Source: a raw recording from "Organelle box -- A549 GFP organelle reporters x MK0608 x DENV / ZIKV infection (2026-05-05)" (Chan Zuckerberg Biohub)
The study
Live A549 human lung adenocarcinoma cells carry one GFP organelle marker and one mCherry virus reporter. Wells combine MK-0608, an inhibitor of viral genome replication, or its solvent DMSO with no infection or infection by dengue or Zika virus.

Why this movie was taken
It is one of 16 fields of well E3, uninfected with 30 uM MK-0608; other wells with this marker are uninfected with DMSO (E2) and Zika-infected with DMSO (E4). Nobody chose it for what it shows. Top left: GFP-SEC61B, marking endoplasmic reticulum (maximum projection, perhaps not the cells' whole depth). Top right: label-free phase, one plane. Bottom left: mCherry pAL17, a Zika translocation sensor; from general knowledge, such sensors sit in the endoplasmic reticulum and enter the nucleus once cut by viral protease. Bottom right: merge, GFP green, mCherry magenta. Four frames, at 0, 6, 12 and 18 h after the first; 0.353 µm per pixel; spinning-disk confocal. Time of drug addition is not given. Cells can move, divide or detach unseen between frames. Contrast is fixed, gamma 0.7; bright parts can saturate; bleaching, drift and focus are uncorrected.

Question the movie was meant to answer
In uninfected cells with the drug, what do the cells, the endoplasmic reticulum marker and the sensor look like over 18 h, and does anything change?

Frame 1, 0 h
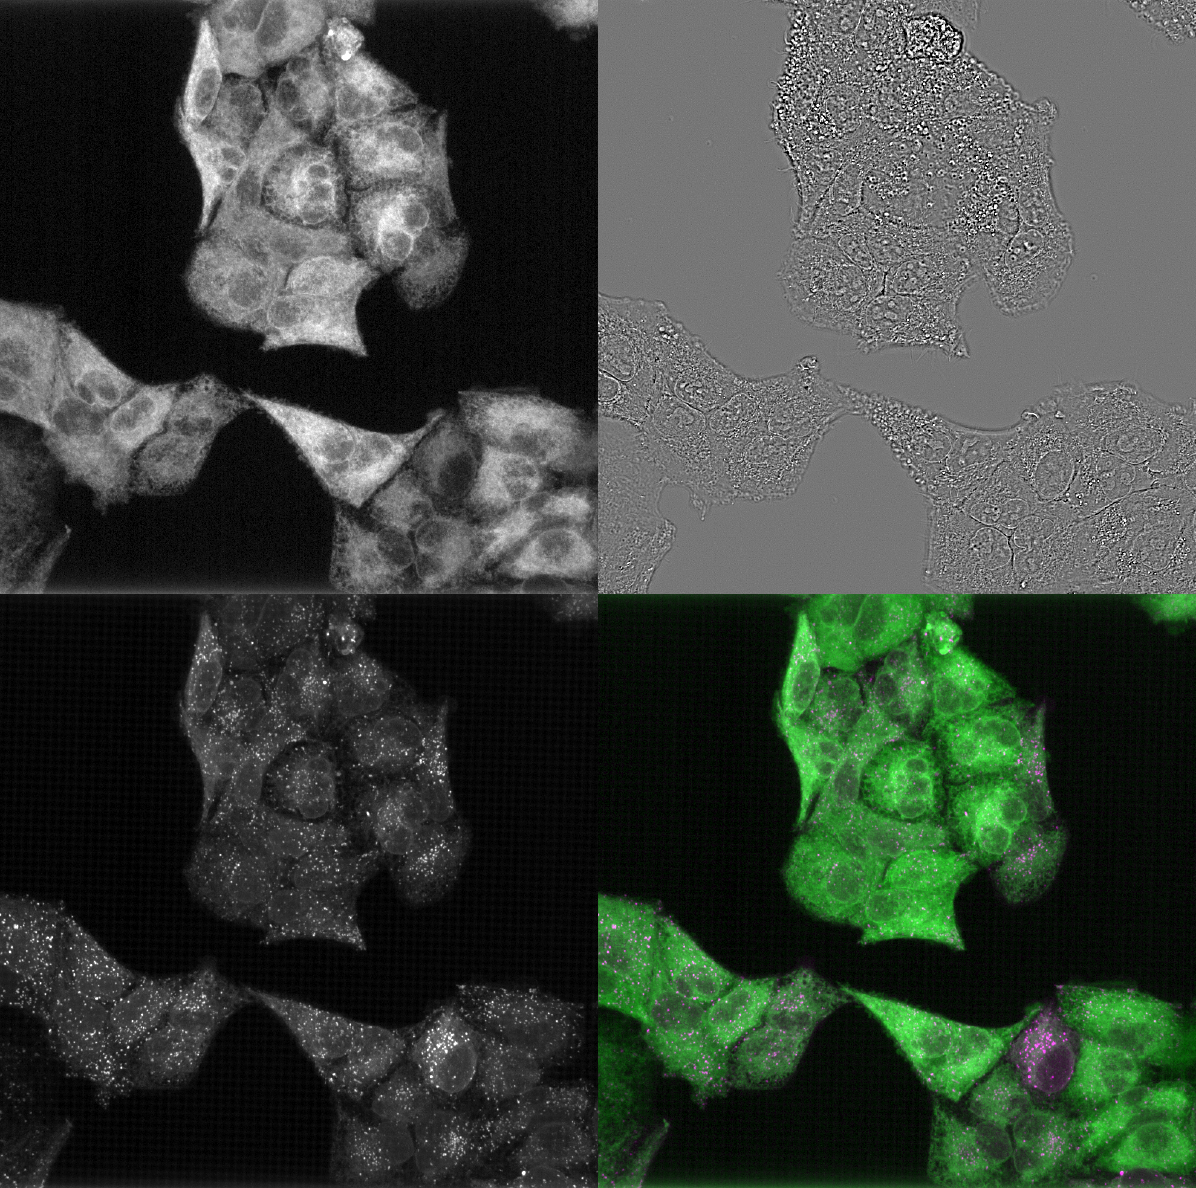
These A549 lung carcinoma cells are growing as flattened epithelial islands, and their endoplasmic reticulum (ER) looks intact at the start. SEC61B belongs to the channel that passes new proteins into the ER. Its GFP signal fills the cytoplasm and outlines the nuclei, because the nuclear envelope is continuous with the ER. Several cells contain two or more rounded nuclear profiles, including a cluster in one cell mid-island, so some are probably multinucleate or have lobed nuclei.

The sensor should stay tethered to the ER unless viral protease cuts it and frees mCherry to enter the nucleus. No virus was added, and no nucleus clearly outshines its own cytoplasm. Instead, the sensor shows many puncta, nuclear rims, and a dim haze that lies over nuclei as well as cytoplasm. These puncta may be lysosomes, where mCherry stays fluorescent (PMC3931630), or aggregates; no marker here distinguishes them. Expression varies between cells: one in the lower island has strong sensor signal but little SEC61B. Its puncta crowd beside the nucleus, and its nuclear haze is roughly three-quarters as bright as its cytoplasm, whereas SEC61B there falls to less than half. Overlying ER alone may therefore not explain the haze; some uncut or leaked mCherry is probably nuclear even without virus.

MK-0608, a nucleoside analogue, targets the viral RNA polymerase, which these cells lack, so this well tests for effects of the drug on the host. Most cells are spread and in contact with neighbours; one rounded, granular cell at the upper island is probably dying. Because the time of drug addition is unknown, this frame may not be a pre-drug baseline.

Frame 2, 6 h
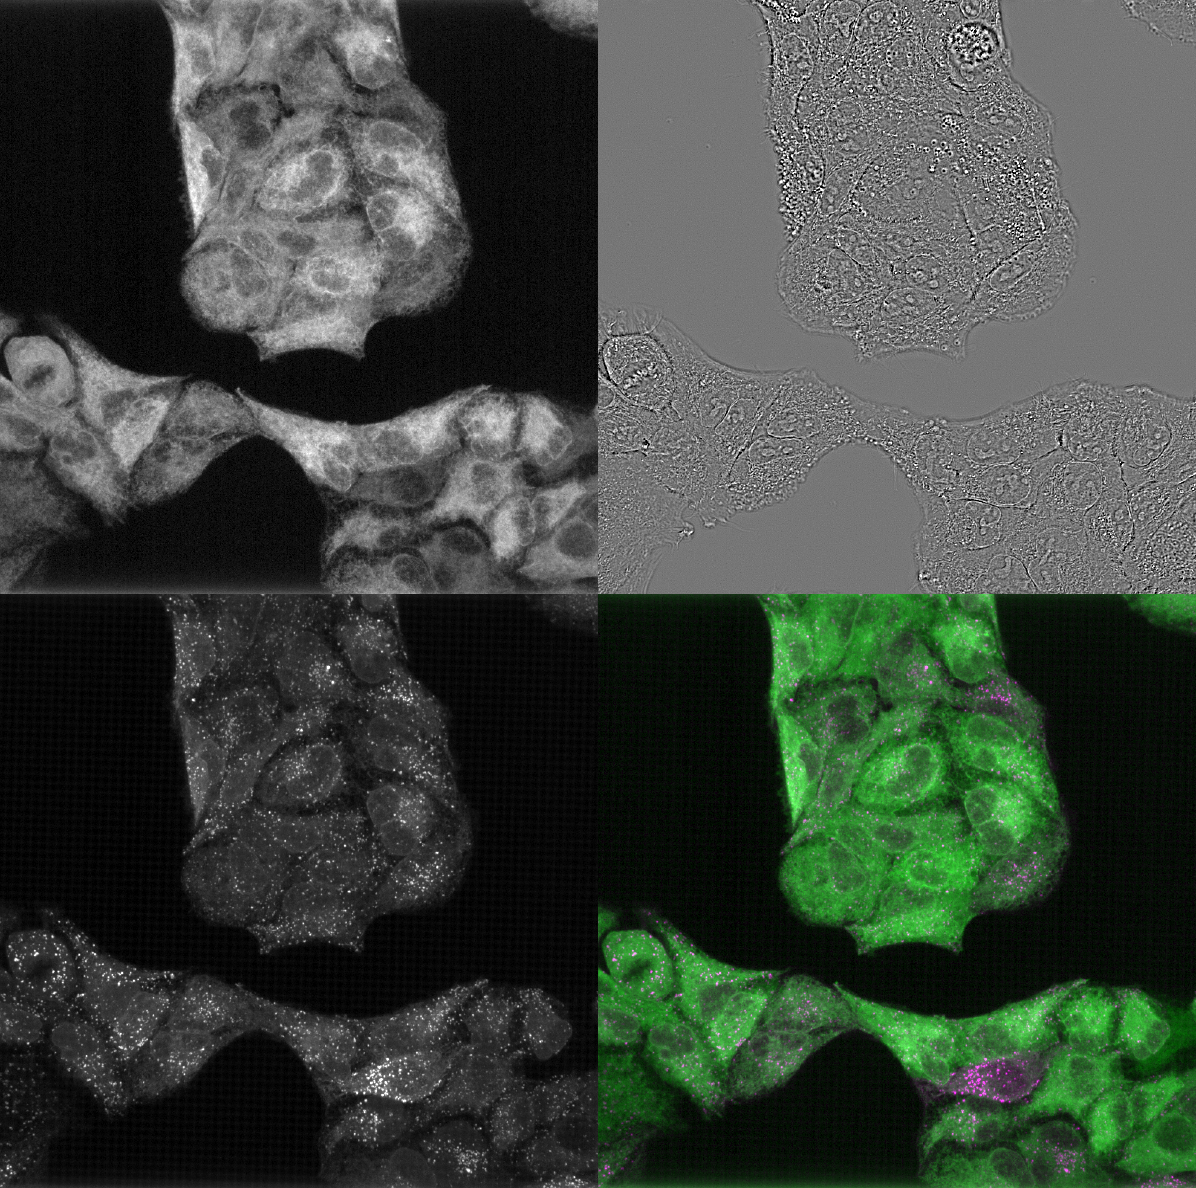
The cells keep moving and cycling under the drug. In the lower-left group one cell has rounded up and is in mitosis, probably metaphase: SEC61B fills its periphery but is excluded from a central bar, the expected position of aligned chromosomes, and no closed nuclear rim remains. The nuclear envelope has evidently broken down, as it does in animal mitosis, and sensor puncta are scattered around the bar. At least this cell has therefore reached mitosis, though one cell cannot give a division rate.

In the upper island, cells have spread and closed the notch on its free edge, and the narrow bridge between the lower groups has broadened, probably through protrusion and rearrangement of contacts. The interphase ER still surrounds distinct nuclei.

The sensor remains punctate, without clear nuclear enrichment even in what is probably the same sensor-rich cell, now elongated. This fits absence of viral protease. A rounded, granular body persists in the upper island but no longer matches a compact, bright SEC61B signal; it may be a dead cell lying on, or engulfed by, a neighbour.

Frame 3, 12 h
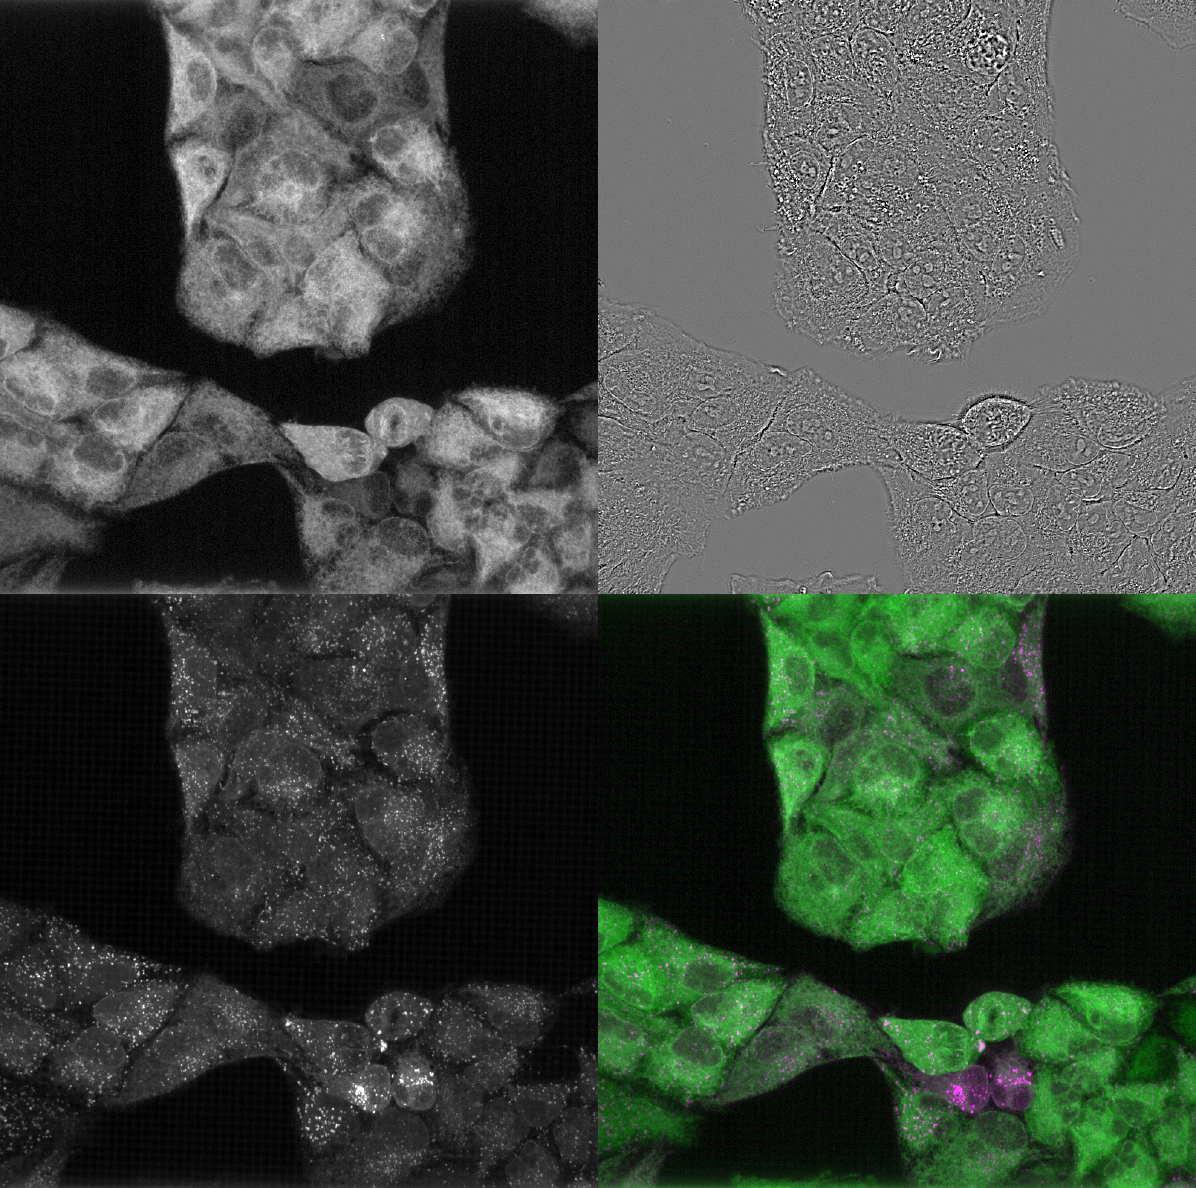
The culture is still proliferating under MK-0608. The mitotic cell of the lower-left group has been replaced by spread cells with closed SEC61B nuclear rims, so it probably divided and its daughters rebuilt their envelopes. The sensor-rich, SEC61B-poor cell is now two smaller neighbours sharing that unusual expression, most simply daughters that inherited both traits.

A new cell has rounded up at the bridge and is probably in metaphase: a narrow central bar excludes SEC61B and the sensor, phase shows a matching band of dense material, and ER membrane rings the zone around it. In other human cells the spindle likewise sits in a membrane-free zone with ER packed outside (PMC9066052). A tapered, partly retracted cell touches it. Two strongly SEC61B-positive interphase cells lay side by side here at 6 h, so these are more likely neighbours than halves of one division. In the tapered cell ER strands cross the nuclear region and no clear nuclear outline shows in phase, so it may be entering mitosis or have a folded nucleus.

Elsewhere the interphase ER keeps its reticular texture and clear nuclear rims, and the islands' margins continue to remodel; a cell edge has entered the lower gap. The sensor remains largely punctate. In the two compact sensor-rich cells, haze over the nuclei is about as bright as the cytoplasm, as it nearly was in the parent cell, so this gives no good evidence of new nuclear entry. The granular body in the upper island persists.

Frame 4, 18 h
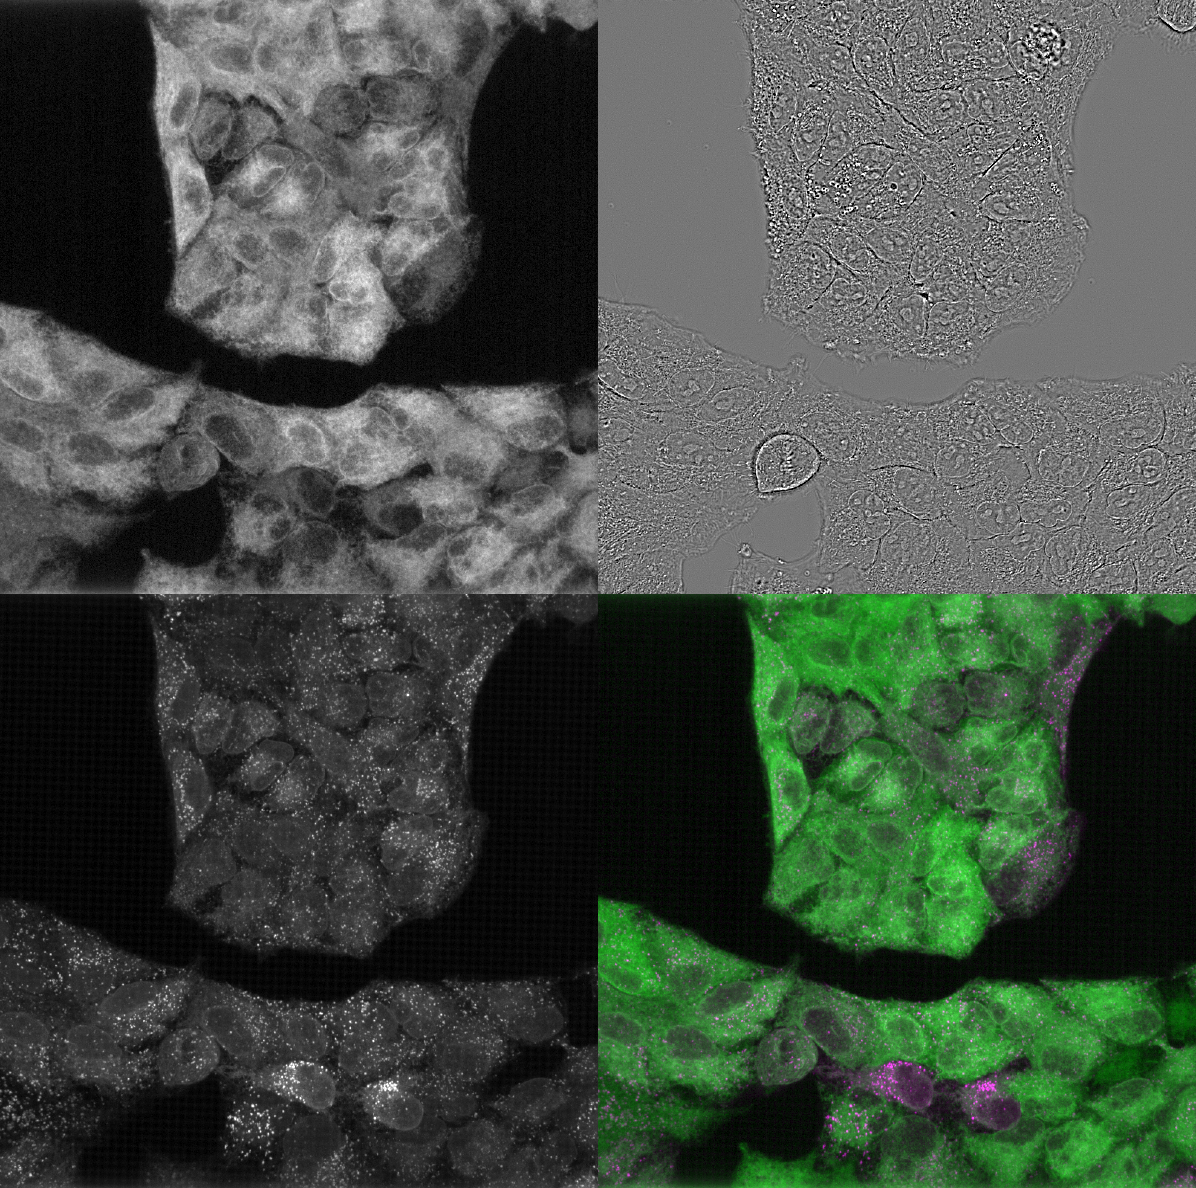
The culture keeps dividing and filling space under MK-0608. One of the bridge's SEC61B-poor cells has probably rounded into metaphase, with a central bar in phase and no clear nuclear rim; its neighbour remains in interphase. In the upper island, two large SEC61B-poor cells have given way to pairs of smaller ones with closed rims, probably daughters. The mid-island cell with clustered nuclear profiles may also have become at least two cells, each with its own bright perinuclear ER.

The rounded mitotic cell and its tapered neighbour on the bridge have been replaced by spread cells, with at least three rimmed nuclei among them, which fits a completed division. Cell spreading and probable division have thickened the bridge and shrunk the lower gap, whose visible part is now about 70% smaller than at 0 h; cells cover about 66% of the field, up from 49%.

The two sensor-rich cells have separated and spread. Puncta still cluster beside their nuclei, which phase confirms by their outlines and nucleoli, and the nuclear haze remains dimmer than most of the surrounding cytoplasm. Because the parent cell looked the same at 0 h, this is reporter background rather than a late change. Elsewhere the sensor stays punctate, at about 61 puncta per 1,000 µm² of cell against 63 at the start, and the ER intact. The granular body persists. No overt toxicity appears, but subtler drug effects need a quantitative comparison with the DMSO well.

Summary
Uninfected A549 cells under MK-0608 behaved as a growing, motile epithelial culture for 18 h, and their covered area rose from about 49% to 66% of the field. SEC61B marked an ER continuous with each nuclear envelope, while the sensor formed many puncta, nuclear rims and a dim haze over cytoplasm and nuclei. At 0 h the islands were mostly spread, with one bright, granular, rounded cell. By 6 h a cell in the lower-left group had probably reached metaphase: its nuclear rim was gone and SEC61B was excluded from a central bar. By 12 h spread cells with closed rims stood in its place, a sensor-rich cell had apparently become two, and a rounded bridge cell was probably in metaphase. By 18 h spread cells had replaced that cell, another bridge cell was probably in metaphase, and pairs of smaller cells had replaced larger ones in the upper island. Spreading and probable division together thickened the bridge and shrank the lower gap. Interphase ER stayed reticular, and the sensor stayed mainly punctate.

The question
Cells, not reporters, changed most: they moved, spread and probably divided (6, 12 and 18 h), while interphase ER kept its texture and nuclear rims in all four frames. Sensor puncta stayed at about 61 to 63 per 1,000 µm² of cell, and no wave of nuclear entry appeared. A Zika-infected field of the same marker shows what entry looks like: many nuclei fill smoothly with mCherry by 12 h. Haze over nuclei, clearest in the sensor-rich cell, is present from 0 h and also in uninfected DMSO fields, so it is baseline rather than a response; whether it is overlying ER or some free mCherry is unresolved. Two DMSO fields also kept spreading (58 to 77% and 61 to 84% covered), as did a second drug field (54 to 91%). The movie answers clearly that no widespread collapse occurs. It answers only partly whether the drug has effects: the addition time is unknown, six-hour gaps hide events, and slower growth or subtle ER stress would need all fields of both wells.

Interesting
First, strong sensor and weak SEC61B occur together in one cell (0 and 6 h) and then in two neighbours (12 and 18 h). Groups of such cells also occur in DMSO fields, one of which shows the reverse: SEC61B-bright, sensor-dark cells whose number grows from two to about four. This suggests inherited expression differences, perhaps transgene silencing or copy number, not a drug effect. I am fairly confident of the pattern, less of the lineage; imaging every 10 minutes and sorting and regrowing such cells would test it.

Second, sensor puncta crowd beside the nucleus in these cells from 0 h, and both apparent daughters show it at 12 and 18 h. They could be lysosomes, where mCherry is known to stay fluorescent (PMC3931630), or aggregates. The clustering is clear, its identity only a guess; LysoTracker, LAMP1 staining and blocking lysosomal degradation would help.

Third, a granular body stays in the upper island throughout, but its compact bright SEC61B signal is gone by 6 h. It may be a dying cell that lost its ER protein, was engulfed and is slowly digested. Granular clusters occur in a DMSO field too, so it need not reflect the drug. Persistence is clear, but death and engulfment are uncertain; a death dye, a membrane label and z-stacks would separate engulfment from a corpse on top.

